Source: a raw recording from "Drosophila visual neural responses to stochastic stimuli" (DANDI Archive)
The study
The authors changed ion channel expression in single cell types of the fly motion-detection circuit, to ask how the timing of excitatory and inhibitory inputs sets the speed tuning of motion detection. Neurons in the optic lobe of living flies were imaged by two-photon microscopy during visual stimulation.

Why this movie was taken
It is one of many recordings, made to compare the visual responses of manipulated and control neurons; it was not chosen for what it shows. This female Drosophila melanogaster carries RNAi against the calcium channel cacophony in CT1, an inhibitory amacrine cell. The one panel shows GCaMP6f in CT1 terminals in the lobula (930 nm excitation; brighter when calcium rises). The clip is 59.69 s from within a longer session (raw frames 5793-6572 of 11577), with 4 raw frames averaged into each movie frame, about 0.31 s apart; faster changes are blurred. Times assume 13 Hz; the series header says 3 Hz, taken to be an error. The stimulus during the clip is not stored. Frames appear already motion-corrected, so black margins or jumps may occur; horizontal stripes or uniform flicker are probably stray stimulus light. Slight smoothing, fixed contrast set for this movie alone, enlarged 2x; scale not recorded, orientation uncertain.

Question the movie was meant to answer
Does calcium in the CT1 lobula terminals of this RNAi fly change over time during the visual session, and if so, where and how?

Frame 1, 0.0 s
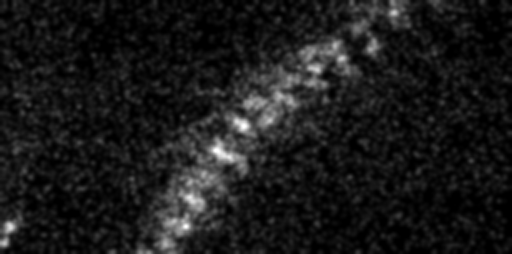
CT1 is a single, probably GABAergic, amacrine cell that serves a whole optic lobe, with one small terminal in nearly every visual column of the medulla (layer 10) and of the lobula (layer 1). Earlier work showed that thin neurites isolate these terminals electrically, so each can act almost as its own local unit. In the lobula, OFF-pathway cells such as Tm9 excite the terminals when their patch of the scene darkens, and CT1 in turn inhibits T5 dendrites, helping to make them direction selective. Cacophony is the pore-forming subunit of a presynaptic voltage-gated calcium channel. Knocking it down in CT1 probably reduces or reshapes calcium entry, and thereby the timing of inhibition, although this fly alone cannot show that without controls.

At this moment the terminals form a beaded, oblique band, as expected for a lobula layer cut across its columns. GCaMP6f is uneven along it: a few terminals stand out while their neighbours stay dim. That could mean higher local calcium, but also more indicator or better focus. The isolated bright spot outside the band may be another CT1 process. One frame gives no baseline, so whether any terminal is responding remains open.

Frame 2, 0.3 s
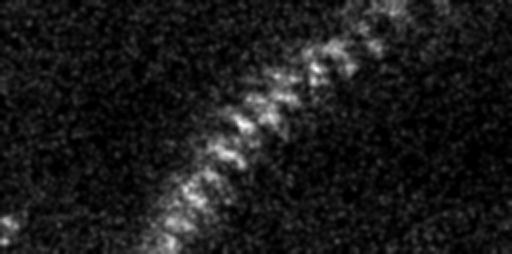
The CT1 terminals show no clear calcium response over this third of a second. The same terminals stand out as before, including the two brightest near the middle of the band. One of these looks slightly dimmer at its peak and more evenly filled along its length, while a neighbour is a little brighter, but opposite changes this small are no more than photon noise or a slight shift in focus would produce.

GCaMP6f can rise and partly decay within one averaged frame, so a brief local transient could be blurred, but a strong rise shared by many columns should have shown. The persistence of the pattern makes standing differences in indicator, resting calcium or focus likelier than momentary activity. Several terminals now appear elongated across the layer, as expected if each extends along its own column. Quiet terminals here cannot be credited to cacophony knockdown, because the stimulus is unknown.

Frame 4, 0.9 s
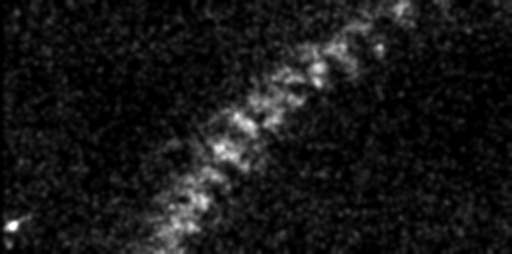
The CT1 terminals still show no sustained or shared calcium rise. One of the two prominent mid-band terminals briefly brightened at 0.6 s and was back near its earlier level by 0.9 s, while several neighbours faded and partly recovered. GCaMP6f could follow a local transient that short, and electrically isolated terminals could produce one, but a one-frame change with mixed signs fits noise or a small tilt of the tissue through the focal plane just as well.

The process outside the band became compact and bright at 0.6 s and was still so at 0.9 s, now with a thin extension toward the band. Two frames are too few to call this a lasting change. The shape supports its being a neurite with a swelling, possibly CT1's. Fine structure appearing along with the brightness suggests it moved into focus, and the dark margin now beside it shows the brain was shifting, so a calcium rise there is possible but unproven.

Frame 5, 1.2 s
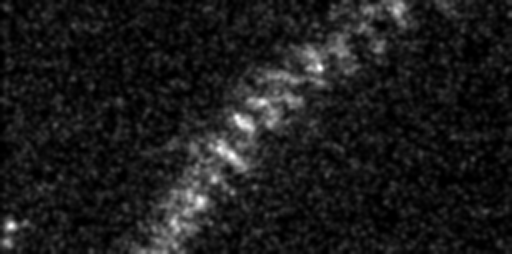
The CT1 terminals still show no shared calcium rise; what changed is mostly which parts of them are sampled. The lower of the two prominent mid-band terminals went from a broad, patchy shape to a narrow rod running across the layer, while its partner stayed about as bright and became more compact. The next terminal down the band faded, and one just above the pair gained a bright spot. Calcium can brighten or dim a terminal but cannot redraw its outline in a third of a second, so a slight change in focal plane, plus photon noise, is the likelier cause. The rod fits a terminal extending along its column. Small local calcium changes could still be hidden within this.

The process outside the band dimmed, its thin extension nearly vanished, and a second spot beside it became clearer, as expected if small tissue movements carry it in and out of best focus.

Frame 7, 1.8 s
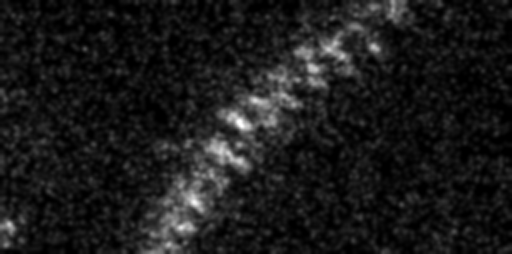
The CT1 terminals again show no shared or sustained calcium rise, so over this 0.6 s any common drive from the OFF pathway is either absent or too weak to see. The lower prominent mid-band terminal lost its rod shape and is broad and patchy again, while its upper partner stretched across the layer at 1.5 s and then regained a compact bright core. Such reversible reshaping favours focus shifts and photon noise over calcium, as does a terminal farther up the band that brightened at 1.5 s and faded by 1.8 s. That last change could still be a brief local transient, since neighbouring terminals did not follow it, but one frame cannot establish that.

The process outside the band was compact and bright at 1.5 s, then dimmer, more diffuse and slightly displaced. It probably drifts repeatedly in and out of focus, though calcium fluctuation remains possible.

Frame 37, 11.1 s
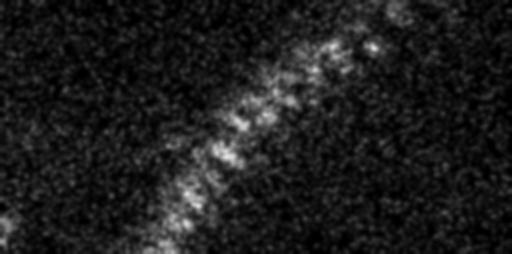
The CT1 terminals stayed near one resting level for the past nine seconds. Their shared GCaMP6f signal, averaged over about two seconds at a time, kept within some 4% of its mean throughout, so no layer-wide calcium response occurred that was strong or long enough to see. The same columns still carry the strongest signal, which supports standing differences in indicator, resting calcium or sampling depth.

The upper prominent mid-band terminal is the best candidate for a local change: it was bright and compact around 9.2-9.5 s, then became dimmer and more broken up by 10.8-11.1 s, about a fifth below its usual signal. Falling calcium could do this, since each terminal can act largely alone. However, a spot just beside it became clearer as it faded, and the process outside the band went from a compact bright spot to a diffuse one over the same two seconds, dimming by a similar proportion. Blurring in both places favours a slight shift in depth. A stimulus-locked decline remains possible, but the missing stimulus record prevents a test.

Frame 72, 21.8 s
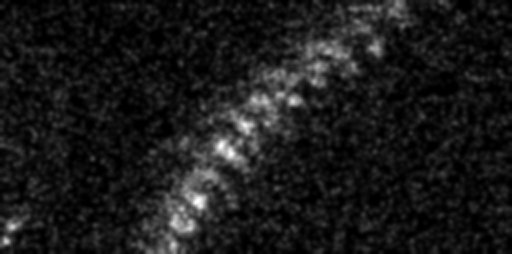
The CT1 terminals show no maintained calcium change from 11.1 to 21.8 s: the same columns dominate, and the shared GCaMP6f signal only wanders by a few percent, with a slight dip near 20.6 s when the tissue also shifted. Any response shared across columns is therefore absent or too weak or brief to see.

The upper mid-band terminal was bright and compact at 20.9-21.5 s and weaker by 21.8 s, much like the decline I considered near 11 s. As then, it faded as the process outside the band changed from a compact spot to a diffuse pair. The lower terminal, by contrast, lost its rod shape at 20.6 s and was compact again by 21.8 s. Recurring, opposite changes linked to shape are best explained by the brain rocking through the focal plane, perhaps driven by muscle or gut movements, which weakens the earlier candidate. The terminal below the pair is now compact and bright, but it had also been so at 20.9 s, between dimmer frames. A small rhythmic calcium signal could still be hidden beneath this motion.

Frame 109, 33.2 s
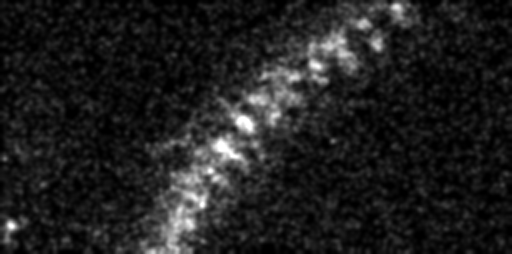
The CT1 terminals brighten together along the whole band, probably because calcium rises in all the columns sampled. After staying near their resting level from 21.8 s, they begin to gain GCaMP6f signal at 30.2 s, rise by about a third by 30.8 s, and hold near 40% above rest from 31.7 to 33.2 s. Every stretch of the layer takes part, by roughly 30-50%, with no clear spread from one end. In a cell whose terminals can act almost alone, that calls for a common cause: a wide-field drive from the OFF pathway, a neuromodulator, or depolarisation of the whole arbor. The background stays flat, so stray stimulus light did not cause it.

The brain lurches sideways in the same moment, furthest at 30.5 s, so the fly probably moved, and a change in depth must be considered. However, the tissue is mostly back in place by 31.7 s, with the same columns dominant, while the terminals stay bright. The contrast between terminals does not sharpen, as better focus would require; signal around them rises as well, probably from terminals out of focus. The thin neurite flanking the band also brightens, whereas the process outside it, once back in view, does not. A calcium rise therefore fits better than focus, though without a calcium-insensitive marker some depth contribution remains possible. The rise happens despite the cacophony RNAi, so the knockdown does not abolish every calcium signal here, but it cannot show how much was lost.

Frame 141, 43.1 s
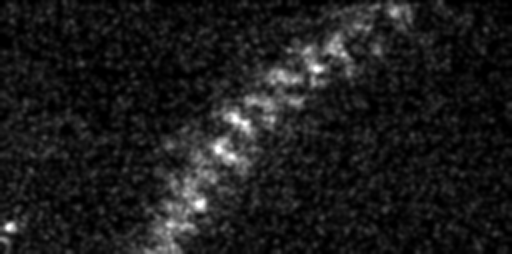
The CT1 terminals relax from their shared rise. GCaMP6f falls smoothly along the whole band, from nearly 40% above rest at 33.2 s to half of that by about 36.6 s, and is still some 9% above rest at 41.2-43.1 s. The fall is roughly exponential with a time constant near 6 s. GCaMP6f releases calcium at about 1-5 per second at 20 °C [PMC5138832], so the indicator alone should fade within about a second. Calcium, or the drive behind it, probably subsides slowly, perhaps as terminals clear it or as a lasting input or modulator wanes. Bleaching cannot explain a rise and return.

The brain meanwhile keeps to little more than its usual small jitter, and the same columns stay dominant as they dim. The process outside the band holds its signal throughout. A slow return of the tissue to its old depth is hard to exclude completely, but it would have to dim every terminal while leaving their pattern and this landmark unchanged.

Within the last two seconds, the outside process fades at 41.8-42.2 s and recovers by 42.5 s, while the upper mid-band terminal weakens at 42.2 s and then recovers. Its lower partner instead changes between rod and patchy shapes, so tissue motion probably still dominates these fast changes. No separate local calcium response is clear.

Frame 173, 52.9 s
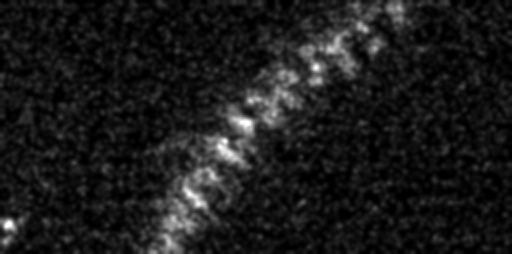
The CT1 terminals complete most of their return toward rest. Their shared GCaMP6f signal slips from about 8% above the earlier resting level at 43-47 s to about 3% by 51.1-52.9 s, as expected for the tail of the shared rise near 30 s, and no second rise interrupts it. The event therefore raised calcium for many seconds, if calcium is what it reports, but did not set a new resting level. The same columns dominate, so the event also left the standing differences between terminals unchanged.

Single terminals still change shape from frame to frame. At 51.4-51.7 s and again at 52.9 s, several in the lower half of the band appear as rods across the layer; around 52.0 s the upper mid-band terminal is bright and the lower ones are patchier. The process outside the band does not follow these shapes consistently: it is faint at 51.4 s but compact and bright at 51.7 s. Varying tilt, small depth shifts and photon noise are enough to explain this, with the rods showing the terminals' columnar extent. Small local calcium signals could still be masked, and nothing here isolates an effect of cacophony knockdown.

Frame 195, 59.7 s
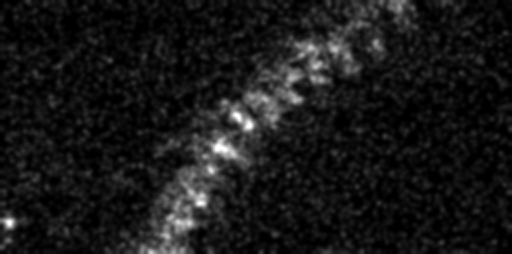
The CT1 terminals end the clip at their original resting level: the shared GCaMP6f signal is within about 1% of its value before the rise at 30 s, with the same columns dominant. That complete return means neither bleaching nor a lasting change of depth has built up, and it supports a calcium event that the terminals fully cleared.

The upper mid-band terminal is a bright rod at 57.8 s, weakens and spreads by 58.8-59.1 s, then returns as two bright spots at 59.4-59.7 s. The process outside the band blurs and sharpens at nearly the same moments, so movement in depth explains this dip better than falling calcium. The lower partner forms its clearest rod at 58.8 s, just as the upper one fades, but is also elongated at 59.7 s beside a compact outside process, so variable tilt and noise probably contribute.

The shared rise at 30-33 s and its slow decay is thus the one clear response of the clip. It occurred once, so it cannot be tied to a stimulus, and no local response repeats. Without stimulus timing or control flies, neither this rise nor the quiet around it can be attributed to cacophony knockdown.

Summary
CT1 is one amacrine cell with a terminal in nearly every column of the lobula's first layer. OFF-pathway cells excite these terminals, which provide inhibition to T5 and respond locally [PMC8371135, PMC6338461]. Here the terminals form a beaded band in which the same columns stay strongest from 0 to 59.7 s. For the first 30 s their shared GCaMP6f signal stays within about 4% of its mean over any two seconds, while single terminals change shape with small tissue shifts. At 30.2 s the whole band begins to brighten; it peaks about 40% above rest at 31.7-33.2 s, then decays with a time constant near 6 s and is back at its starting level by the end.

The brain lurches sideways as the rise begins, furthest at 30.5 s, so the fly probably moved. It is mostly back in place by 31.7 s, yet the terminals stay bright and dim only slowly. Their pattern is unchanged, they do not become sharper, and the process outside the band keeps its signal. A shared calcium rise is therefore the better explanation, with some contribution from depth not excluded.

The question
Yes, most probably, once. Calcium in the CT1 lobula terminals appears to rise together in every stretch of the band at 30-33 s, by roughly 30-50% in fluorescence, and to return over the next 20 s or so. No local response stands out from noise: changes in single terminals, mainly the mid-band pair (near 11, 21 and 58-59 s), come with altered outlines or blurring elsewhere, and averaging could hide brief events. None of four other clips examined, two from control flies and two from other RNAi flies, shows a shared rise of this size, but their stimuli are unknown too. Nothing can be attributed to cacophony knockdown, except that it does not prevent this rise.

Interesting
First, terminals thought to work almost independently rise together, within about a second. Wide-field darkening could drive many columns at once, or depolarisation could spread through the arbor. I am confident the rise is shared, but not of its cause. Imaging medulla and lobula terminals together, with the stimulus recorded, would separate these.

Second, the rise begins with probable movement of the fly, so it may reflect behavioural state. Octopamine modulates this pathway, but an octopamine agonist reduced Tm9 responses to full-field darkening [PMC8371135], so stronger Tm9 drive is not the obvious route. My confidence in this link is low, since it happened once. Filming the legs and body, with a calcium-insensitive red marker and in darkness as well as during stimulation, would test it and settle the role of focus.

Third, the fluorescence decays over about 6 s, slower than expected from GCaMP6f alone at 20 °C [PMC5138832]. Either the input lasts or the terminals clear calcium slowly, and cacophony knockdown might matter to either. I am fairly confident of the time course, not its reason. Comparing decays after matched, brief drive in control and RNAi flies would tell.

Fourth, the process outside the band keeps two neighbouring spots and does not brighten with the terminals, whereas the thin neurite flanking the band does. The outside process may belong to another cell or to a part of CT1 that calcium does not reach. Its steadiness is fairly certain, its identity is not. Sparse labelling, or matching a volume scan to the connectome, could identify it.

